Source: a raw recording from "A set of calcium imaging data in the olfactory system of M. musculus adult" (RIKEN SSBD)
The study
In vivo two-photon GCaMP imaging of the adult mouse olfactory system (sensory neuron cell bodies, their axon terminals in bulb glomeruli, and mitral/tufted cells), comparing activity during nasal airflow and during odors. Most recordings are narrow strips scanned fast enough to follow single sniff cycles.

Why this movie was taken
It is one of four similarly described running-wheel recordings. It shows the olfactory bulb of a Thy1-line mouse expressing GCaMP6f (brighter when calcium rises) in mitral/tufted cells; that these are dendrites in glomeruli is inferred. Awake natural breathing is inferred from the file name, although the archive title says artificial sniffing. No odor is listed and sniff times are unknown. Both panels show the same 425 x 24 µm strip, 0.66 µm per displayed pixel after 3x enlargement. Top: fluorescence in gray, lightly smoothed. Bottom: dF/F against the mean of the whole movie, not a pre-stimulus baseline, with 5 µm blur: black no change, red +30%, yellow +80%, white +150% or more, blue -25%, cyan -50%. 447 frames, 0.034 s apart, cover 60.0 to 75.0 s of a 480 s recording. Motion and bleaching are uncorrected, and detector offset is not subtracted.

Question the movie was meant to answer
Does mitral/tufted calcium signal change over time in a mouse on a running wheel, and if so where in the strip and with what timing?

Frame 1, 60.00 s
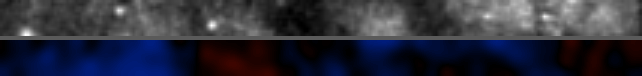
Mitral and tufted cells are the output neurons of the olfactory bulb. Each typically sends one apical dendrite into a single glomerulus, where sensory axons sharing one odorant receptor release glutamate onto its tuft, while periglomerular and short-axon cells shape that input. Depolarization lets calcium into the tuft and GCaMP6f brightens. From other work, nasal airflow alone can drive sensory neurons, partly through their mechanosensitivity, so a glomerulus can pulse with breathing even without added odor. GCaMP6f decays over hundreds of milliseconds, so rapid sniffs may merge into a plateau. Running could add faster breathing, arousal-related modulation, or tissue movement.

The strip crosses several patches of diffuse fluorescence, probably dendritic tufts of neighbouring glomeruli, separated by dimmer gaps. The few compact bright spots may be thick dendrites or small cell bodies.

At this instant, calcium signal is uneven: much of the strip sits modestly below its own movie mean, while the patch bordering the darkest gap is slightly above it and the brightly labelled end is near it or marginally above. Neighbouring territories therefore differ in activity state, but "below mean" need not be inhibition; it could simply be a lull between responses that raise the average.

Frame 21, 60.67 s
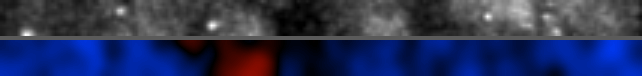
Neighbouring glomerular territories are active at different times, on top of a quicker rhythm that many of them share. Mitral/tufted calcium rises modestly across much of the strip at 60.07 to 60.10 s, most in the territories farthest from the brightly labelled end (about +5 to 10%) and hardly at all in the patch bordering the darkest gap. That rise is gone within about 0.1 s, but the middle tuft and near part of the brightly labelled end climb back to or slightly above their means at about 60.27 and 60.50 s. By 60.57 to 60.67 s the bordering patch rises nearly alone, to about +20% at its brightest, while most other territories sink 10 to 20% below their means.

A spacing near 0.2 s would suit fast sniffing, which spans 2 to 12 Hz in awake rodents (PMC7378796), but also the 3 to 8 Hz stepping of head-fixed running mice (PMC7046600), and neither is recorded here. Sideways tissue shift stays below about 0.5 µm. Axial movement could add to the shared pulses, but would hardly raise one patch alone.

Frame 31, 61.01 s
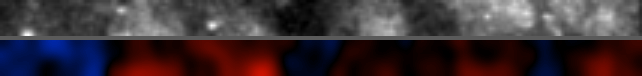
Most glomerular territories now brighten almost together, consistent with a shared excitatory drive depolarizing many mitral/tufted tufts. They first sink further, reaching their low around 60.74 to 60.77 s, then partly recover by 60.84 s, with a small early rise in the brightly labelled tuft. The main step comes between 60.94 and 61.01 s: the territories next to the bordering patch, the middle tuft and the brightly labelled end go from below their means to above them. A rise this fast fits GCaMP6f following a burst of input, perhaps an inhalation.

The patch bordering the darkest gap stays raised in part throughout and strengthens from about 60.94 s, so it does not strictly alternate with its neighbours. The territory farthest from the brightly labelled end is recovering but is still about 10% below its mean at 61.01 s, so it lags this event. Most compact spots brighten slightly or hold steady as the tufts brighten, so nothing in them points to a focus shift.

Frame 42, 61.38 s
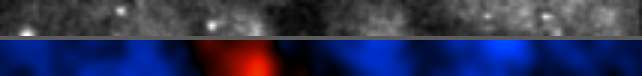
The shared excitation peaks and collapses, leaving the patch bordering the darkest gap as the only strongly active territory. The broad rise is fullest at 61.04 to 61.08 s, strongest in that patch and the neighbouring tuft. The territory farthest from the brightly labelled end joins last, peaking just above its mean at 61.11 s.

The middle tuft falls to about 10% below its mean by 61.14 s and part of the brightly labelled end follows, while the bordering patch's neighbour fades more gradually, until about 61.24 s. The bordering patch dips too, at 61.18 s, then climbs back to nearly +40% at its brightest by 61.35 s, as a second decline takes every other territory well below its mean by 61.38 s. This broad-then-solitary sequence resembles the earlier one, supporting glomerulus-specific timing, perhaps tied to breathing, though two sequences do not prove a rhythm.

The first drop is shared by the patch, so axial movement may contribute to it. The second is not, since the patch rises while its surroundings fall, which argues against uniform dimming.

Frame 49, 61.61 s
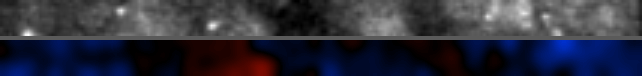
The solitary response winds down while the other glomeruli reach their low and begin recovering together. The patch bordering the darkest gap is at its highest at 61.35 to 61.41 s and falls to a weak elevation by 61.55 s, consistent with its excitatory input easing and calcium being cleared from its mitral/tufted tufts; by 61.61 s it is edging up again. Most surrounding territories keep sinking until 61.48 to 61.51 s, then climb to or near their means by 61.61 s. The patch's neighbour leads, already recovering from about 61.45 s, the middle tuft and near part of the brightly labelled end follow at 61.55 s, the territory farthest from that end slightly later, and the outermost labelled part still lags.

This recovery probably reflects renewed shared drive, but it is not yet a full response. Its low comes roughly 0.7 s after the previous one, several times longer than the 0.2 s flicker seen at the start, so it may be a slower modulation rather than a single breath. Some compact spots dim around 61.48 s and later brighten, so axial movement may contribute to the shared dip and recovery.

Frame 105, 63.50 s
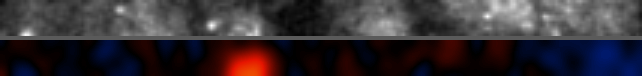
The glomerulus bordering the darkest gap responds repeatedly and largely alone. Calcium in its mitral/tufted tuft rebounds to about +35% at its brightest by 61.68 s, returns to near its mean by 61.92 s and stays there at 62.25 s. It then rises by 62.49 s and stays up for about half a second, with local peaks near +37% at 62.66 and 62.96 s, before returning to near its mean at 63.20 s. By 63.50 s it has climbed again to about +40%. Each response is concentrated in the same part of the patch, so a subset of dendrites probably carries much of it.

The shared recovery does not build into a strong broad response: the neighbour, farthest territory and outermost tuft reach only about +10% near 62.0 s, and the near part of the brightly labelled end does so at 62.15 s. The farthest territory rises as modestly at 62.93 s and from 63.09 to 63.23 s, the latter when the bordering patch is quiet. Their partial independence fits glomerulus-specific input and inhibition. Small pulses about 0.2 s apart run through most other territories but are weak in the bordering patch, and may be individual sniffs or steps.

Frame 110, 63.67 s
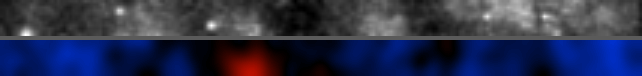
The solitary response peaks and then fades, while the surrounding glomeruli lose calcium signal together. The tuft bordering the darkest gap reaches about +50% at its brightest between 63.53 and 63.57 s, and a weaker rise extends across it toward the nearby compact spot, so more of its dendrites probably become active than the focus noted at 63.50 s. By 63.67 s it is down to about +20%, and the weaker part has faded first.

Most other territories stay near their means until 63.57 s, then sink below them by 63.63 to 63.67 s; the outermost labelled part was already low and falls further. Excitatory drive is probably easing across many glomeruli, with the bordering glomerulus active later than its neighbours. Lateral inhibition might contribute but cannot be separated here. The surrounding decline is only about 10 to 15% and nearly simultaneous across the strip, so axial movement may add to it, although the compact spots hold their positions.

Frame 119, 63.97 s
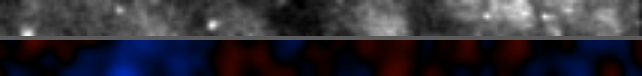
The glomeruli come out of their shared low in two brief, weak pulses rather than one lasting response. In the first, at 63.73 to 63.77 s, the territory farthest from the brightly labelled end rises most, from about 16% below its mean to its mean, and the bordering patch's neighbour and the middle tuft reach about their means with it. The middle tuft and brightly labelled end then sink again, to their low at about 63.87 s. In the second pulse, at 63.90 to 63.97 s, they slightly exceed their means and the farthest territory is close to its own, while the neighbour, barely raised at 63.83 s, falls back to nearly 10% below. Meanwhile the bordering patch fades to a weak elevation, probably as calcium clears from its dendrites.

The two pulses are about 0.2 s apart, and different glomeruli take the larger share of each. Successive sniffs reaching glomeruli with different strength could explain this, as could step-linked tissue movement, and the deviations above the mean are only a few percent.

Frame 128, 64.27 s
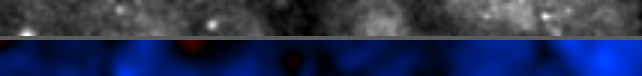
The glomeruli slip back into a shared low without another broad response, so the weak pulses in my last note did not build. The middle tuft and near part of the brightly labelled end lose their slight elevation by 64.04 to 64.07 s. The patch bordering the darkest gap follows, falling from weakly raised to about or below its mean as residual calcium probably clears from its dendrites. Around 64.17 s the middle tuft and the bordering patch's neighbour return briefly to about their means, a change too small to call a response. By 64.27 s nearly all territories are below their means.

The clearest change is in the outermost labelled tuft, which declines steadily from near its mean to roughly -25%. A gradual drop over about 0.25 s fits loss of excitatory drive and GCaMP6f decay. Inhibition or local axial movement could contribute, but the nearest compact spot stays bright, arguing against a large focus shift there.

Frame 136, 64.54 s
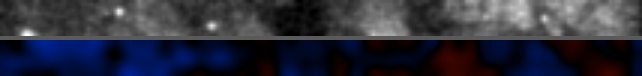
Weak excitation returns in two small pulses shared by most glomeruli, ending the low without yet producing a strong response. The first comes at 64.37 to 64.41 s. The bordering patch's neighbour shows it best, climbing from about 12% below its mean to just above it across most of the tuft, but the near part of the brightly labelled end and the outermost tuft rise by about 10% and the middle tuft by a little less. All fade again by 64.47 to 64.51 s. The territory farthest from the brightly labelled end stays low throughout, so not every glomerulus joins.

The second pulse is at 64.54 s, when the outermost labelled tuft, roughly -25% at 64.30 s, reaches about its mean, the near edge of the brightly labelled end rises modestly above its own, and the middle tuft and the patch bordering the darkest gap return close to theirs. The pulses are less than 0.2 s apart, so each may be one sniff, or one step if tissue movement contributes. The second rests on one frame.

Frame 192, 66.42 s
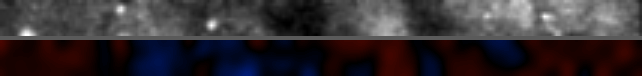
A different glomerulus now responds largely alone, showing that solitary activity is not special to the patch bordering the darkest gap. That patch does brighten first, to about +25% in part at 64.74 s with weaker rises around it, but most territories are below their means again by 64.84 s. The middle tuft and near part of the brightly labelled end then respond together at 65.35 s, to roughly +20%. At 65.55 s a broader rise raises nearly every territory except the outermost part by about 5 to 15%. At 65.78 s the bordering patch's neighbour alone reaches about +20 to 25%, while the patch itself is low. The sharp boundary favours calcium entry driven by input to that glomerulus.

From 66.09 s most territories are raised together, including the bordering patch and the one farthest from the brightly labelled end, and by 66.26 s the outermost labelled tuft is strongest, near +25%. By 66.42 s the neighbour and bordering patch are below their means while others keep weak elevations. The neighbour's solitary response thus falls between two broad rises, and a fixed order is not evident.

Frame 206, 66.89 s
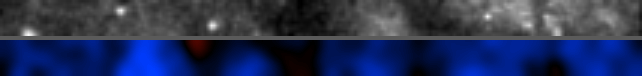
A further wave of shared excitation recruits the glomeruli one after another, then ends almost everywhere at once. The middle tuft leads: its mitral/tufted calcium rises from 66.49 s to more than +20% at its brightest by 66.56 s, while the brightly labelled end changes little. The bordering patch and its neighbour join at about 66.66 s with the outermost tuft, and the territory farthest from the brightly labelled end comes last, at 66.69 to 66.73 s. The middle tuft's lead is one small pulse, and the others join on the next, so this spread of about 0.2 s may be successive sniffs recruiting different glomeruli.

By 66.83 s most territories are below their means, and by 66.89 s the neighbour is lowest, near -30% in part. The bordering patch falls too, so a late solitary response does not follow every broad rise. The fall amounts to about 20% in 0.1 s and spares no tuft, so axial movement may add to the loss of drive, although the compact spots give no consistent sign of it.

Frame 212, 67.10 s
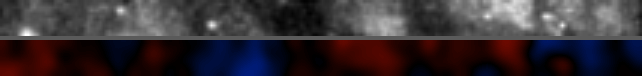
Shared excitation returns, and mitral/tufted calcium climbs again in a staggered order. The collapse in my last note first deepens: most territories reach their low around 66.93 to 67.00 s, with the bordering patch's neighbour lowest at roughly -30% in part. The middle tuft and near part of the brightly labelled end are close to their means by 67.03 s and modestly above by 67.06 s. The territory farthest from that end lags, then rises above its mean by 67.10 s, when the neighbour has only reached about its mean.

The middle tuft led the previous wave too, about 0.5 s earlier, so it may respond at shorter latency to a common drive. That gap spans about three of the 0.2 s pulses, so the two waves are probably not consecutive breaths if each pulse is one sniff. The patch bordering the darkest gap and much of the outermost labelled part remain below their means, so recruitment is incomplete.

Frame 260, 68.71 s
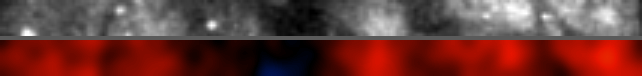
Shared excitation returns more strongly, preceded by a solitary response in the bordering patch's neighbour. The wave at 67.10 s is over by 67.37 s. A further rise at 67.43 to 67.50 s is clearest in the outermost labelled tuft and the middle tuft, each about +20% at its brightest, and the territory farthest from the brightly labelled end follows with a smaller one near 67.80 s, before a strip-wide low at 68.17 s. From 68.31 to 68.48 s the neighbour alone is raised, to about +30% in part, and it is back at its mean by 68.54 to 68.61 s. By 68.71 s the middle tuft and the outermost labelled part reach roughly +30%, with somewhat smaller rises in the farthest territory and much of the brightly labelled end, and the neighbour is climbing again with them.

The neighbour also responded alone about 0.3 s before the broad rise at 66.1 s, so it may repeatedly receive earlier input or be released earlier from inhibition. The patch bordering the darkest gap stays near or below its mean, so it does not join every broad event. Its absence favours neural drive over uniform focus change.

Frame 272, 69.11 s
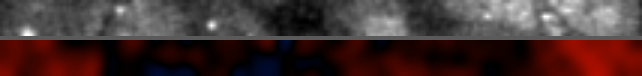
The shared excitation peaks and then withdraws unevenly, with calcium staying raised longest at the two ends of the strip. The bordering patch's neighbour brightens to nearly +40% at its brightest by 68.81 s. By 68.85 s it, the middle tuft, the farthest territory and the outermost labelled tuft are near +30%, and the near part of the brightly labelled end about the same. The bordering patch shows only a small, brief rise in one part, so its mitral/tufted dendrites probably receive little of this drive.

Most territories drop by about a quarter to a half by 68.91 s. The farthest one returns to about +30% at 68.98 to 69.01 s and then fades, the neighbour recovers in part, and the middle tuft does not. At 69.11 s the outermost tuft, about +20%, is the clearest response left. Longer input or weaker inhibition there could explain the persistence. The brief dip and partial rebound fit one cycle of the 0.2 s flicker riding on a longer elevation, so the dip need not mean that the drive had ended.

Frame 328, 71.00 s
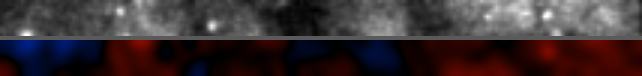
The bordering patch's neighbour gives the largest part of another broad response. A small rise at 69.25 to 69.32 s touches most territories, then nearly all reach a low at 69.48 to 69.52 s. The near part of the brightly labelled end recovers first, to about +10% by 69.55 to 69.62 s, while the neighbour is still at its lowest. The neighbour's mitral/tufted calcium rises from 69.72 s and reaches nearly +40% at its brightest by 69.89 s. The farthest territory and the outermost labelled tuft follow, holding about +20% until 70.16 s, while the middle tuft rises only slightly. By 70.36 s only the neighbour is still just above its mean, and a shared low follows until about 70.6 s. From then to 71.00 s it stays close to its mean, and the brightly labelled end weakly recovers.

The neighbour thus leads the two ends of the strip again but not the near part of the brightly labelled end, so its input may be early only relative to some glomeruli. The bordering patch is partly below its mean at 70.06 s while the others are raised, so different input timing or lateral inhibition may separate them.

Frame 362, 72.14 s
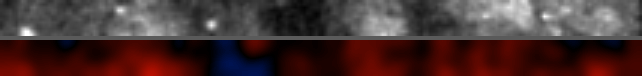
The territory farthest from the brightly labelled end loses least as its neighbours go through a full loss and return of excitation. Its mitral/tufted signal jumps from below its mean to about +20% at 71.20 to 71.23 s, when the middle tuft and brightly labelled end rise by about 10%. It then fluctuates around its mean, slightly above at 71.57 and 71.91 to 71.97 s, while most other tufts sink below theirs, deepest at about 71.84 s. That partial sparing suggests longer input or weaker inhibition there, and argues against uniform focus change as the sole cause of the low.

The bordering patch's neighbour falls furthest, below -25% in part at 71.84 s. As a broad rise returns, the middle tuft leads at 72.11 s, the near part of the brightly labelled end is with it, and the neighbour reaches its mean then and about +20% in part by 72.14 s. The neighbour therefore does not lead every event. The patch bordering the darkest gap again stays mostly below its mean.

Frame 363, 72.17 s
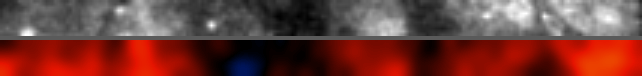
The shared excitation reaches its broadest extent so far in this event, and the outermost labelled tuft jumps furthest. Its mitral/tufted signal goes from near its mean to about +40% at its brightest in one frame, while the bordering patch's neighbour and the territory farthest from the brightly labelled end climb to about +30%. The middle tuft, which was up first, gains less. A common input burst, perhaps an inhalation, probably reaches these glomeruli at slightly different latencies.

The patch bordering the darkest gap changes differently: most of it only recovers to about its mean, and one part stays below. It may receive weaker or later input, or more local inhibition.

A jump this large in 0.034 s is near the limit of GCaMP6f's rise, so a focus shift could add to it. The thin dark lines beside the outermost tuft stand out more, but mainly because the tuft around them brightens, and the compact spots hold position.

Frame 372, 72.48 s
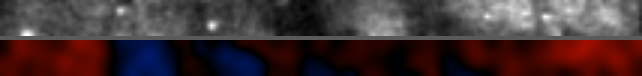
The shared excitation peaks and then decays at a different rate in each glomerulus. The territory farthest from the brightly labelled end overtakes the outermost labelled tuft. Its mitral/tufted calcium reaches nearly +60% at its brightest, and about +50% averaged over the tuft, by 72.24 to 72.28 s, the largest response I have noted, with a sharp edge against its less active neighbour. The bordering patch now rises slightly above its mean, so it receives this drive weakly.

The bordering patch's neighbour fades fastest, from about +40% at 72.24 s to near its mean by 72.44 s and below it by 72.48 s. The farthest territory and outermost tuft are still raised by roughly +15 to 20%, as these two ends were in the event around 69 s. Larger or longer input, or weaker local inhibition, could explain this persistence.

Most of this decline takes about 0.2 s, compatible with GCaMP6f decay, and the compact spots stay in place, favouring calcium clearance after input ends.

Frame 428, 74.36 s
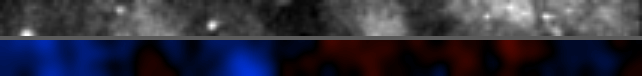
Strong shared excitation gives way to a quieter period, with weak activity that differs between glomeruli. The two ends of the strip lose their lingering calcium by about 72.58 s, so their persistence after the last event was brief. The middle tuft is then the clearest active one, at about +10 to 15% near 72.75 s. The bordering patch's neighbour sinks to nearly -20% at 73.08 s, then rises to about +10% at 73.49 to 73.55 s largely alone. Between 73.8 and 74.0 s the middle tuft, both parts of the brightly labelled end and the farthest territory rise together by about 10%, before a shared low near 74.1 s. By 74.36 s the middle tuft and near part of the brightly labelled end are slightly above their means, while the farthest territory is about 13% below.

The patch bordering the darkest gap stays mostly below its mean, near -25% in part at 73.72 and 74.36 s, with a slight rise near 73.95 s. It gave the solitary responses before 64 s, which raise its movie mean, so this low probably reflects lost excitatory drive. Added inhibition or slow focus drift remain possible; general bleaching is unlikely, since the other territories do not decline across the recording.

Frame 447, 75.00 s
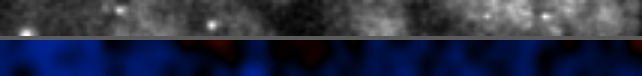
The patch bordering the darkest gap regains its late response, repeating the broad-then-late order seen near 60 to 61.4 s. Its neighbour and the middle tuft rise slightly at 74.39 s, and the neighbour alone stays just above its mean at 74.46 s. By 74.56 s weak shared excitation raises the neighbour, middle tuft and brightly labelled end by about 10%, with small parts reaching +20%. The bordering patch has only just passed its mean then, but peaks at about +30% in part at 74.70 s and keeps about +20% at 74.80 s, when most other tufts are near or below their means. The outermost labelled tuft also lingers, more weakly. By 75.00 s nearly all are low again.

The patch lags the shared rise by about 0.15 s, and later input or delayed release from inhibition in this glomerulus could explain that. Its recovery shows that its long low was not simply bleaching or permanent focus loss. Timing clearly differs between glomeruli, but without sniff or wheel traces its link to breathing or running remains a guess.

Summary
Mitral and tufted cells extend apical dendrites into glomeruli, where receptor-specific sensory axons excite them and local interneurons shape their output. GCaMP6f brightens as calcium enters these dendrites, so each probable glomerular territory reports its own drive. Activity varied on two time scales. A faint ripple, about 5 to 6 cycles per second and roughly 8% peak to trough, ran almost in step through most territories but weakly in the patch bordering the darkest gap. Over it lay slower broad rises lasting a few hundred milliseconds, the clearest near 61.1, 66.3, 66.7, 68.8, 70.0 and 72.2 s with weaker ones at 65.55, 67.5 and 74.6 s, and responses confined to one territory. The bordering patch responded late or alone at 60.6, 61.4, 61.7, 62.5 to 63.0, 63.5 and 74.7 s, up to about +50%, but contributed little between about 67 and 74.5 s. Its neighbour responded alone at 65.8 and 68.4 s. The largest response, nearly +60%, came from the territory farthest from the brightly labelled end at 72.24 to 72.28 s, and the two ends of the strip decayed slowest in the largest events. Breathing may drive the ripple, with receptor identity and inhibition setting each territory's timing, but neither was measured.

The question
The movie answers it partly. Calcium signal clearly changes over time, and differently by place. The solitary responses at 62.5 to 63.0 and 63.50 to 63.57 s, the neighbour alone at 68.4 s, the uneven decay from 72.24 to 72.48 s and the late response at 74.70 to 74.80 s show this best. The slow rises keep no steady rhythm, but the ripple recurs about every 0.17 to 0.2 s throughout, and a similar one appears in the three companion running-wheel recordings. Its rate suits fast sniffing, which spans 2 to 12 Hz in awake rodents (PMC7378796), and sniffing raises mitral/tufted fluorescence even in clean air (PMC3610170). Stepping of head-fixed running mice, 3 to 8 Hz (PMC7046600), is an equally good match, so step-linked axial movement could contribute. Sideways shift stayed below about 0.5 µm. Without sniff or wheel traces, the movie cannot link timing to breathing or running.

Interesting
1. The shared ripple is weak in the bordering patch and reaches the farthest territory about 25 ms later than the middle tuft, although scan order could add part of that lag. Glomeruli may therefore differ in how strongly and when each sniff drives them. I am confident of the ripple, less so that it is neural. Recording nasal airflow and paw movement with a calcium-insensitive reference dye would test it.

2. The bordering patch can respond after its neighbours, as at 61.38 and 74.70 s. This could mean later input or release from lateral inhibition. I am fairly confident of the delay, but not of its cause. Sniff-aligned averaging, then blocking local inhibition, would test it.

3. The same patch led the solitary activity before 64 s, was largely quiet from about 67 to 74.5 s and then recovered, while its neighbour became more active. Recruitment may shift with sniffing pattern, arousal or running. I am moderately confident, since slow focus drift could contribute, though the recovery argues against bleaching. Recording wheel speed, pupil and respiration with volumetric imaging over the full 480 s would test it.

